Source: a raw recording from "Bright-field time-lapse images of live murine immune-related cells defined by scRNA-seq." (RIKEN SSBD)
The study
The depositors filmed single live mouse cells, then isolated each with an automated cell picker and profiled it by single-cell RNA sequencing, which gave its type. One set covers three cell lines (T cell, leukemia, hematopoietic progenitor), the other primary blood mononuclear cells (CD4+ T, CD8+ T and B cells).

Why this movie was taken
It is one of many recordings in a collection pairing label-free images with sequencing-defined cell types, and was not chosen for a particular event. It is centred on one cell of the hematopoietic progenitor line, imaged in a mixture of the three lines (inferred from the file name). Greyscale bright field, Nikon Ti2-E, 20x objective, one focal plane; brightness is optical contrast and depends on focus, not a reporter. 30 frames, 1 min apart, 0 to 29 min. The field is a 32 x 32 µm crop, enlarged 4x (0.08 µm per pixel as shown), with fixed contrast and no frames averaged or dropped. The crop appears re-centred on the cell, so travel cannot be measured and surrounding objects may shift. Any other cell is of unknown type. No treatment or control is recorded; medium, temperature and substrate are unknown.

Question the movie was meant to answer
What do the shape, outline and internal texture of a live cell of this type look like over 29 min, and do they change?

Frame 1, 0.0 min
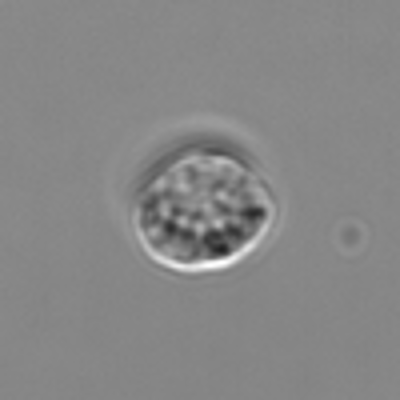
This is a single mouse hematopoietic progenitor-line cell, alive and unlabelled. Progenitors of this kind grow in suspension, with a large nucleus in a thin rim of cytoplasm. In leukocytes generally, a contractile actomyosin cortex under the membrane sets cell shape: even tension rounds the cell, while local actin assembly or weakening of the cortex lets it protrude, polarise or crawl. Mitochondria, vesicles and granules are moved about by motors and cytoplasmic agitation. The recording asks how steady this cell's outline and texture are over 29 min, as a label-free counterpart to its sequencing-defined identity.

At the start the cell is compact and intact. Its sharply focused part is about 11 by 9 µm and tapers to blunt corners, but one broad flank carries a blurred, dark, smooth crescent reaching about 2 µm beyond the sharp edge. With it the whole profile is nearly round. The crescent could be part of the cell body lying above or below focus, as in a tilted or lobed cell, or a broad bleb; one frame cannot say which. The darkest bodies gather toward the side opposite the crescent. These could be mitochondria or vesicles crowded beside an off-centre nucleus, but no nuclear envelope can be resolved, and the side nearer focus would also look more granular. I see no cleavage furrow or condensed chromosome plate, so nothing indicates division.

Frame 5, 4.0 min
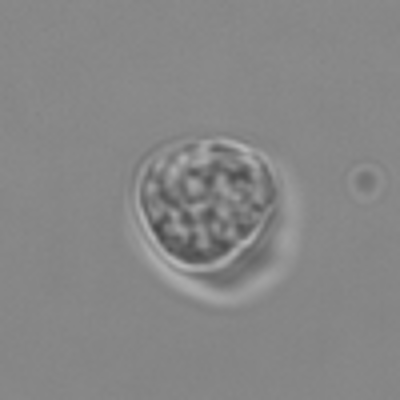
The cell changes its sharp profile from minute to minute, but its whole silhouette alters less than that profile suggests. The focused outline passes from a flattened form to one about 12 µm long across the former short axis, becomes nearly round at 2 min, turns angular at 3 min and is now a blunt wedge. The blurred crescent seen at the start covers part of the flank that seems to lengthen, so much of the early elongation is probably overhanging cell body coming into focus as the cell tilts or settles. Uneven cortical tension could still make the corners, and their quick turnover makes fixed adhesion unlikely.

At 3 min, coarse granules curve around a smoother region, which allows an off-centre nucleus with organelles crowded beside it. A minute later the texture is evenly mottled, so either the organelles mixed, the cell turned, or the focal plane now cuts it differently.

The overhang is not new. A dark, smooth band about 2 µm wide again lies beyond the sharp edge at 2 min, on the same flank as at the start, and a crescent almost 3 µm wide now lies on another side, where none was visible at 3 min. A single bleb should not change flank, so a lobe carried round by rolling, or a tilt that changes direction, explains it better; separate blebs remain possible.

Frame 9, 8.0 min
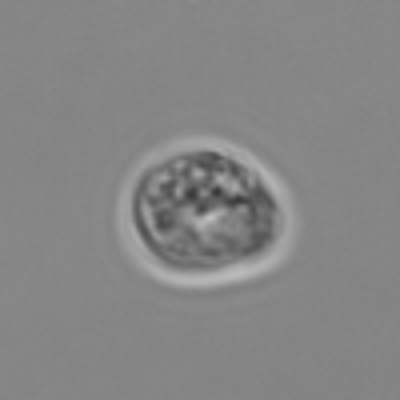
The cell loses its overhanging edge and shows a compact oval, about 11.5 by 9.5 µm. The crescent is still present at 5 min, shifted along the same flank and narrower, shrinks to a small remnant at 6 min, and is gone now. Over the same minutes the rim and halo become more even around the cell, and its total silhouette hardly shrinks. That fits a tilted or lobed cell settling level, or rolling, better than the retraction of a large protrusion. Overhangs have also been visible on and off for at least 5 min, whereas blebs in other cells expand in about 10 to 30 s and retract over 1 to 2 min (PMC4632591). A series of blebs or ruffles is not excluded. The border's change from a thin bright line to a dark rim with a wide halo shows that the cell's height relative to focus also changed.

The interior is again divided: coarse dark granules crowd one half, and a smoother region fills much of the other, with a bright slit between them. An off-centre nucleus is one reading, the slit perhaps being a fold or its edge. Because the texture was mixed at 7 min, rolling or a new focal section explains its abrupt return more easily than wholesale organelle sorting. No furrow has appeared.

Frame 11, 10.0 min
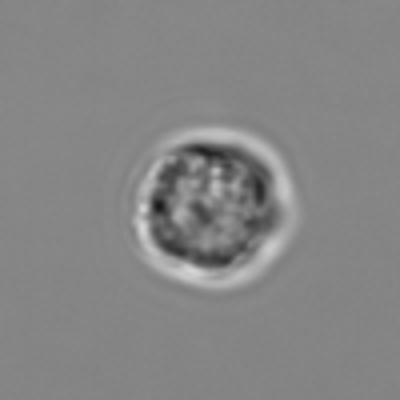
The cell rounds up again while its surface stays mechanically restless: the oval shortens to about 10.5 by 10 µm, as expected if cortical tension evens out or if rolling presents a different profile. The cortex is still not uniform. At 9 min the border is finely knobbed beside the granules and shallowly dented on the opposite flank, and now a blunt bulge beside a flattened stretch interrupts the curve. Small ruffles or folds of slack membrane could produce these. The dent is one-sided, so it is not a cleavage furrow.

At 9 min the cell also shows an axis. Granules form a cap along the knobbed edge, and on the far side a thin arc closes off the textured body, leaving a smooth, organelle-poor band about 1.5 µm wide beneath the dented flank. The region inside the arc, with grey patches that could be nucleoli, may be a large nucleus, but the arc is open and could equally mark a step between a thick cell body and a lower lobe. A minute later dark material lies around most of the periphery, the centre is mottled and the band is gone. Viewing the axis more end-on after a roll would explain this, though refocusing or organelle movement could contribute.

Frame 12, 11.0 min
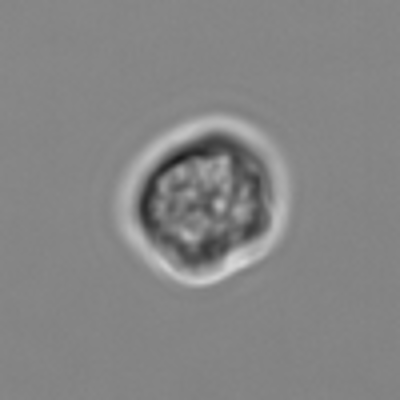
The cell loses its brief roundness within a minute and becomes angular again, now about 11 by 9.5 µm, so the near-round state at 10 min was not a stable resting shape. The flank that was flattened beside the bulge is now slightly concave, between two blunt corners. Locally stronger cortical contraction could draw it inward, or slack membrane could fold there, but a rolling cell could also bring an existing dent into profile. No matching dent lies opposite, so this still does not look like a cleavage furrow.

The fine knobs on the opposite side have given way to a smooth, thick dark edge, which a change in edge height or focus could produce without any loss of surface folds. Inside, the mottled centre within a darker periphery persists, but the two most distinct dark peripheral bodies are no longer recognisable. They probably moved out of focus or turned with the cell, so organelle transport cannot be inferred.

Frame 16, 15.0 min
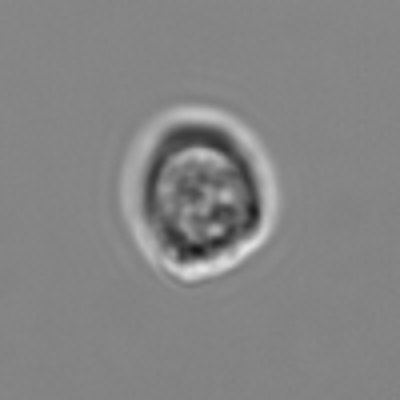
The cell keeps deforming but never settles into a crawling polarity. The dent seen at 11 min has smoothed out by 12 min, when a different flank is indented and ragged and the side opposite it is smooth; the ragged edge is gone a minute later. The cell then passes from egg-shaped to broad and blunt, and is now an oval of about 11.5 by 9.5 µm with one angular, roughened end. Shifting cortical tension probably drives this, with some rolling. No pseudopod or uropod persists.

The cell again shows a two-part organisation. At 13 min fine arcs line the tapered end, and now a rounded, mottled region about 7.5 µm across has a crisp curved edge there, while dark granules crowd the roughened end. Outside the curve lies a smooth dark crescent about 2 µm wide, on the side away from the roughness, as at 9 min. It may be organelle-poor cytoplasm, though an out-of-focus sloping edge would look alike. The rounded region may be a large off-centre nucleus, but its edge is crisp at one end only, so a thick cell body ending at a lower lobe is just as likely.

The pattern of bright spots and a dark central patch at 14 min recurs now, turned by about 20°. The cell therefore probably turned a little in the plane without rolling far, so refocusing or real reshaping better explains the sharper boundary.

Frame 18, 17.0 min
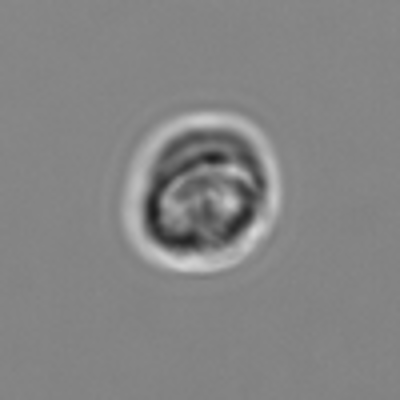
The cell blunts its angular end while the clear zone at its opposite end widens, and it keeps much the same size, about 11 by 9.5 µm. At 16 min the angular end has become a broad base with a shallow notch; by 17 min that base is evenly curved. Local cortical contraction could round off the corner, although tilting could contribute.

The mottled body changes from nearly round to a flattened dome, roughly 7.5 by 6 µm, as the organelle-poor crescent beyond it grows from about 2 to 3 µm. The outer border does not advance, so this is not an extending protrusion. If the body is the nucleus, it has been displaced and deformed, or turned to show a narrower profile. The new nested arcs, however, also fit a fold or step between a thick lobe and a lower one, and such a fast change of shape fits a step seen at a changing angle better than a stiff nuclear boundary. Optical fringes may add to the arcs.

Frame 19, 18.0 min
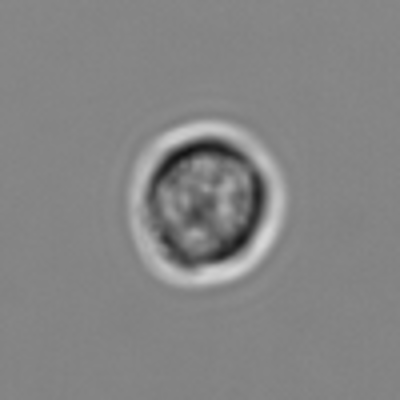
The cell loses its two-part organisation within a minute while its outline barely changes. The 3 µm clear crescent and nested arcs are gone, and fine mottling now reaches nearly to a thick dark rim all around, yet the cell is still about 10.5 by 9.5 µm. Had the clear lobe simply been retracted, the cell should have shortened. More likely the cell rolled and now shows the boundary face-on, or the thick cell body spread into the lobe and smoothed out the step between them. A focus shift could add to the change.

Such rapid loss does not by itself show that the organelle-poor zone was short-lived, since a roll would hide a lasting lobe. It does make the rounded body seen at 15 min as likely to have been the thicker part of the cell as the nucleus. A nucleus could lie centrally here, but no envelope is distinguishable.

The surface is still uneven: one flank is finely knobbed beside a blunt point, probably small ruffles or membrane folds, while the rest is smooth. No cleavage furrow is visible.

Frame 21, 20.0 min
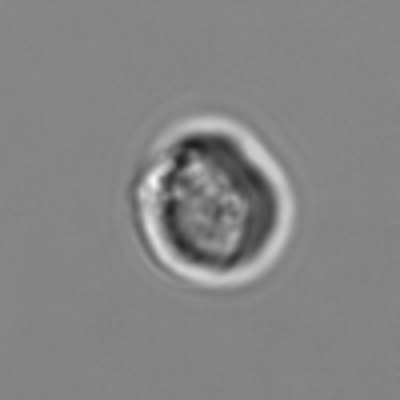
The cell builds a rough bulge on one flank while a smooth, organelle-poor zone reopens on the opposite side. At 19 min it is egg-shaped, about 11 by 9.5 µm, with a small smooth dark wedge beside its narrow end. A minute later that zone runs down the whole flank, up to about 2.5 µm wide, and the mottled body is squeezed or turned into an oval of roughly 8.5 by 5.5 µm. The outline above it is slightly indented.

The bulge appears within one minute and reaches about 2 µm past the dark border. Its jagged texture suits actin-driven ruffles or folded membrane better than a smooth bleb, although focus could exaggerate it. A faint line continuing around that flank may be a thin lamella or only an optical fringe.

The same pairing, a rough flank facing a smooth, clear one, was visible at 9, 12 and 15 min, each time pointing a different way. A cell with one lasting axis, a smooth lobe at one end and ruffled membrane at the other, that rolls in and out of profile would give this. A lobe that repeatedly forms and collapses is still possible, and so is tilt, which sharpens one side while blurring the other.

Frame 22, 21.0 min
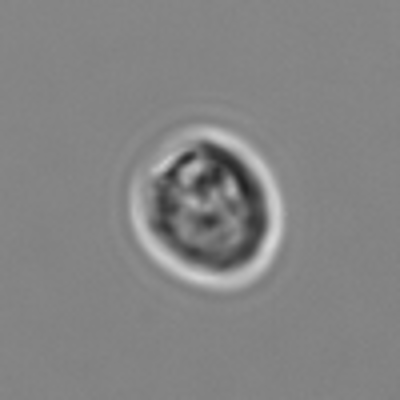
The cell takes its rough bulge back in within a minute, leaving a flattened facet about 3 µm long, edged by a thin bright line. Absent at 19 and 21 min, the bulge lasted under two minutes, which fits a ruffle or small protrusion whose actin was dismantled or pulled in by cortical myosin. The line may be its folded remnant. The faint outer contour has gone too, so it was not a lasting lamella.

On the opposite flank the dent has rounded out and the clear zone has narrowed to a dark rim about 1 to 1.5 µm wide, as mottled material extends toward it. These linked changes could mean that cortical tension evened out and cytoplasm shifted back, but a small roll could produce all of them.

The interior is coarser, with bright patches and dark bodies near the facet and another near the centre. These cannot be matched confidently to earlier granules, and refocusing may contribute. The cell remains a compact, slightly angular oval, about 10.5 by 9.5 µm, without persistent polarity.

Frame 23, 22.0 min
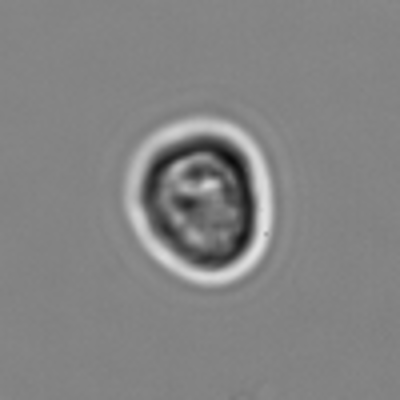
The cell smooths its surface and absorbs the facet left by the rough bulge. That flank is now rounded, the bright line along it is gone, and a continuous border encloses a blunt egg about 10.5 by 9 µm. This fits cortical tension spreading evenly again over a site where actin-rich folds have been dismantled, so the whole episode, from bulge to smooth edge, took about two minutes. A small roll could instead have carried the facet out of profile.

The dark rim is now thick and deep nearly all the way round, with a stronger halo, which points to a changed focal height. The narrow rim I read at 21 min as a remnant of the clear zone may therefore be partly optical.

Inside, a bright bar lies between two dark patches near the blunt end, while finer grey texture fills the rest. An off-centre nucleus beside clustered organelles remains possible, but no envelope is resolved. No protrusion or cleavage furrow is visible.

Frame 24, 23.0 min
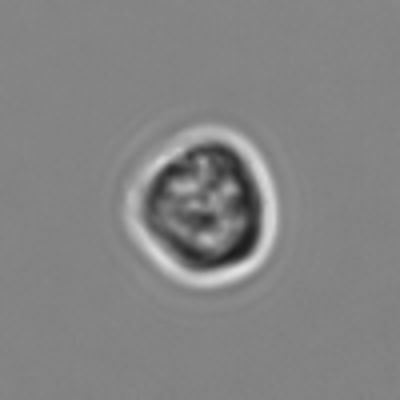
The cell turns angular again within a minute, so the even surface at 22 min was another passing state. It is now a blunt-cornered wedge, about 10.5 by 9.5 µm, with one flank drawn nearly straight and its dark rim interrupted by a notch roughly 1 µm across. Locally stronger cortical contraction or a small fold of slack membrane could produce this; a slight roll could also bring an existing crease into profile. Nothing matches the notch on the opposite side, so it does not suggest a cleavage furrow.

Inside, the bright bar between two dark patches breaks up into coarse mottling, with scattered bright patches and one dark body near the centre. This arrangement resembles the one at 21 min, with the central dark body and several bright patches in nearly the same places and little turning. The cell therefore probably rolled little over these two minutes, and a passing focus change accounts for much of the different look at 22 min. That favours real reshaping of the outline, and it removes the asymmetry that hinted at an off-centre nucleus. The cell extends no clear protrusion.

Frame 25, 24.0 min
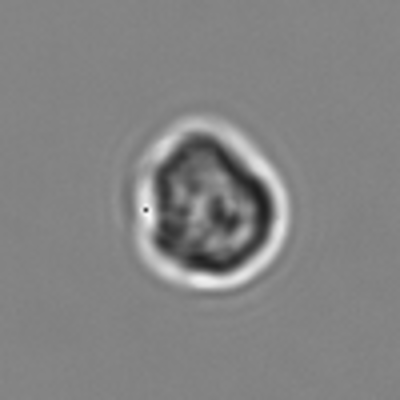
The cell elongates again, drawing out one end into a blunt, narrower lobe so that it becomes pear-shaped, now about 11.5 by 9.5 µm. The flank between this lobe and the wide part, smoothly convex a minute ago, is now slightly concave, while the opposite side is faceted. Uneven cortical contraction could pinch in that flank and push cytoplasm toward the narrow end, although a roll could show a similar profile. The concavity has no partner directly opposite, so it does not look like a cleavage furrow. The notch seen at 23 min has closed or turned out of profile, which fits a transient fold.

The narrow end is now finely textured, whereas dark bodies lie near the centre and crowd beside the faceted flank. That may be renewed organelle asymmetry, but with no resolved envelope it does not locate the nucleus.

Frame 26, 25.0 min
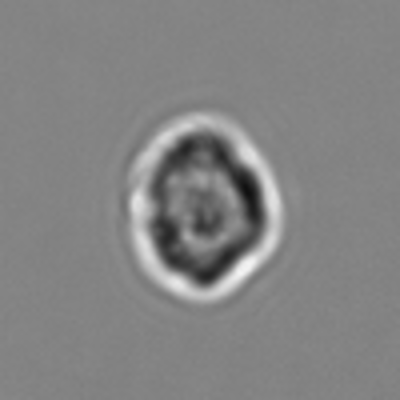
The cell stretches further and draws its broad end out into a blunt point, so the pear becomes a lemon shape of about 12.5 by 9 µm, among its most elongated profiles so far. The concave flank beside the narrower lobe has persisted and sharpened, and the opposite side now has a small dent where its dark rim thins. Cortical contraction along both flanks could squeeze cytoplasm toward the ends. The dents are offset by several micrometres and do not form a paired constriction, so there is still no convincing cleavage furrow.

A dark cluster beside the dented flank and a forked dark body near the centre have plausible counterparts a minute ago, with little turning between. If they are the same structures, the cell rolled little, which favours real reshaping. The finer central texture, now enclosed by a dark periphery and partly by a bright arc, may be a central nucleus, but thickness or focus could produce the same pattern.

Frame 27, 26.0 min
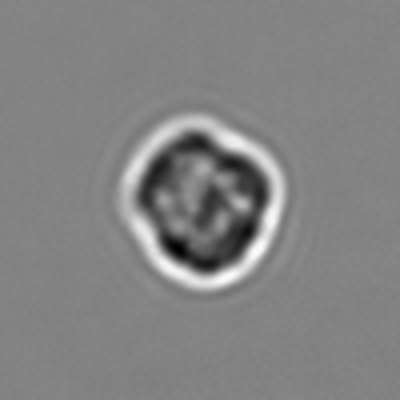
The cell reverses its elongation within a minute, shortening and broadening to about 11.5 by 10 µm, so the lemon shape was another passing state and not the start of stable polarity. The concave flank has sharpened into a notch beside a rounded shoulder, and a shallow dent remains on another flank. Both lie about 20 to 30° further around the edge in the same direction. If they are the same features, the cell has probably turned slightly in the plane while its cortex relaxed toward a rounder form, though tilting could also shorten the profile. The indentations are still not directly opposite, so they do not form a convincing furrow.

Inside, the forked central body has been replaced by an oblique dark bar about 3 µm long between bright patches. It may be the same structure turned, an organelle cluster or a nuclear fold. Its uneven edges and unlabelled contrast do not justify calling it a chromosome plate. The bright arc is gone, weakening the case for a central nucleus.

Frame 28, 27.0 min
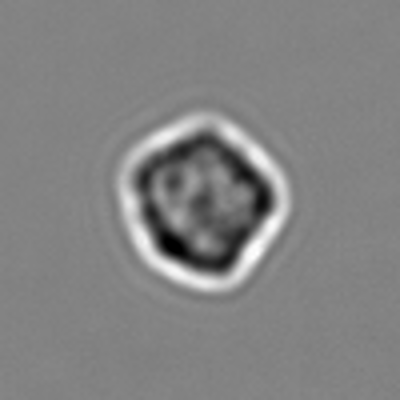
The cell loses its notch within a minute and pulls its outline into a blunt pentagon, about 11.5 by 10 µm. The notched flank is now nearly straight, while another flank, convex a minute ago, has become flat to slightly concave. No neighbour is in view to press on it, so uneven cortical tension between stiffer or actin-rich corners probably produces the facets, though brief attachment at the corners cannot be excluded. The flattened flank has no matching indentation opposite, so there is still no furrow.

Much of the remaining outline matches the previous one turned by only about 10°, which suggests that the lost notch reflects cortical reshaping more than a large roll. A very dark cluster keeps almost the same place beside one flank, but it lies in a rim that is itself darkening with defocus, so it is a weak landmark, and the interior pattern does not independently fix the orientation.

Deeper inside, the oblique bar has faded to a diffuse central patch, further weakening any chromosome-plate reading. A round dark body about 1 µm across, with a paler surround, now lies near one corner. It could be a vesicle, granule or nucleolus brought into focus. The finer-textured centre may include the nucleus, but no envelope is resolved.

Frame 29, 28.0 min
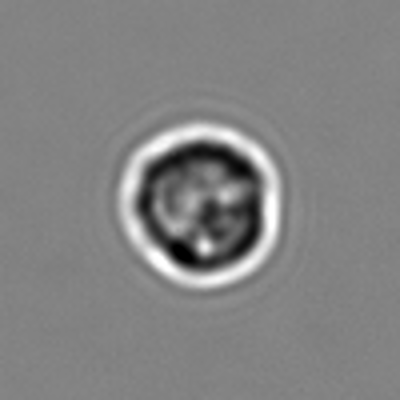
The cell pulls in its corners within a minute and rounds up to about 10.5 by 10 µm, so the pentagon was another passing state. The flat-to-concave flank now bulges outward, leaving only a slight shoulder and a short flattened stretch elsewhere. Cortical tension has probably evened out around the cell, and such quick loss of the corners argues against lasting attachments there. The footprint is only slightly smaller, and the thicker dark rim and stronger halo show that focus changed too, so no change in height or volume can be read from it.

The very dark peripheral cluster and the bright spot beside it both remain, close to their earlier positions. That hints that the cell rolled little, but the cluster is part of the defocus-darkened rim and the interior pattern fits other orientations almost as well, so reshaping and a partial roll both remain open. The spot, now sharper, could be a refractile vesicle or droplet, or only a focusing effect. The round dark body has blurred into a grey streak, while the central patch is darker and branched. Neither change locates the nucleus, and no furrow is visible.

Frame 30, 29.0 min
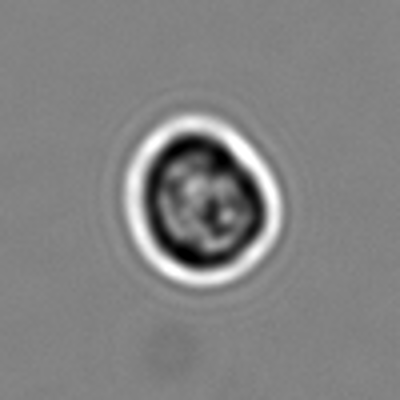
The cell breaks its roundness once more, lengthening to about 11 by 9.5 µm as one convex flank becomes straight to slightly concave above a blunt corner. Locally stronger cortical contraction could flatten that flank and push cytoplasm toward the ends. The shoulder on the other side has smoothed out, so tension has probably been redistributed around the cortex.

The branched central patch and the pattern around it stay near their previous positions with little turning, so the cell probably rolled little and most of this is real reshaping. The dark peripheral cluster now merges with a rim that is nearly as dark elsewhere, so it no longer serves as a landmark. The sharp bright spot beside it is gone and a fainter one lies beside the central patch; movement or refocusing could explain either. No nuclear envelope is resolved, and the flattened flank has no opposite partner to suggest a furrow.

Over 29 min, then, the cell stays intact and compact while its outline shifts repeatedly within minutes, without division or a stable crawling front. Its halo has strengthened more than fourfold since 4 min, so the cell has drifted steadily away from focus. The apparent change from sharp granules to a mottled centre in a thick dark rim is largely optical, and the texture is too dependent on focus and orientation to map organelles.

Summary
A progenitor-line cell in suspension is shaped by the actomyosin cortex beneath its membrane. Even tension rounds it, while uneven tension, local actin assembly or membrane folding makes corners, dents and bulges. This cell stayed compact, mostly 10 to 12.5 µm long, but rarely kept one outline for more than a few minutes. A blurred, smooth overhang about 2 µm wide lay beyond its sharp edge at 0 and 2 min, appeared on another flank at 4 min and was gone by 8 min. The cell was nearly round at 10 min and angular at 11 min. A smooth, organelle-poor band, already visible at 9 min, widened from 2 to 3 µm between 15 and 17 min, vanished at 18 min and reappeared by 20 min. A rough bulge at 20 min had collapsed to a facet by 21 min and smoothed by 22 min. The cell stretched into a lemon shape at 25 min, became a pentagon at 27 min, rounded at 28 min and lengthened again at 29 min. Shifting cortical tension probably drove much of this, with some rolling or tilting, especially before 20 min. No stable crawling front, uropod or cleavage furrow formed.

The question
The movie answers the question partly. Outline is the clearest part: the cell is an intact, blunt oval that repeatedly becomes angular or dented, as at 11, 21, 25 and 29 min, without dividing or crawling. The earliest outlines are less certain, because part of the cell lay out of focus. Texture changes in the image from coarse granules at 0 min to a mottled centre inside a thick dark rim at 29 min, but the halo strengthens more than fourfold between 4 and 29 min. The cell drifts steadily away from focus, so this trend does not establish organelle rearrangement. The nucleus is never securely resolved. Three other recordings of this line also change outline within minutes, one of them with a round knob lasting several minutes, and two hold a steady halo, so restless outlines recur but this focus drift is not typical. Four cells still cannot define the type.

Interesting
1. Facets and dents come and go within 1 to 2 min. The internal pattern keeps its orientation from 21 to 23 min and from 28 to 29 min while the outline changes, which suggests real reshaping there, so cortical tension may fluctuate without a lasting cue for migration. At 27 to 28 min the orientation is ambiguous. Confidence is low to moderate. Fast 3D imaging with an actin reporter would separate reshaping from rolling, and myosin inhibition should damp it.

2. The rough bulge at 20 min lasts under two minutes. It could be an actin ruffle, a folded membrane or a bleb; its jagged edge slightly favours a ruffle, since its lifetime also fits a bleb (PMC4632591). Confidence is low to moderate. Membrane and actin labels at second-scale intervals would help: a new bleb should start without cortical actin, a ruffle should be rich in it.

3. A smooth, organelle-poor zone recurs, and at 9, 12, 15 and 20 min it faces a rough or knobbed flank. The early overhang may be the same lobe. The cell may have a lasting axis, smooth at one end and ruffled at the other, that rolls in and out of view; or it may repeatedly exclude organelles from one side; or tilt may blur one side. Confidence in any one is low. Nuclear, mitochondrial and membrane dyes with z-stacks would distinguish them.

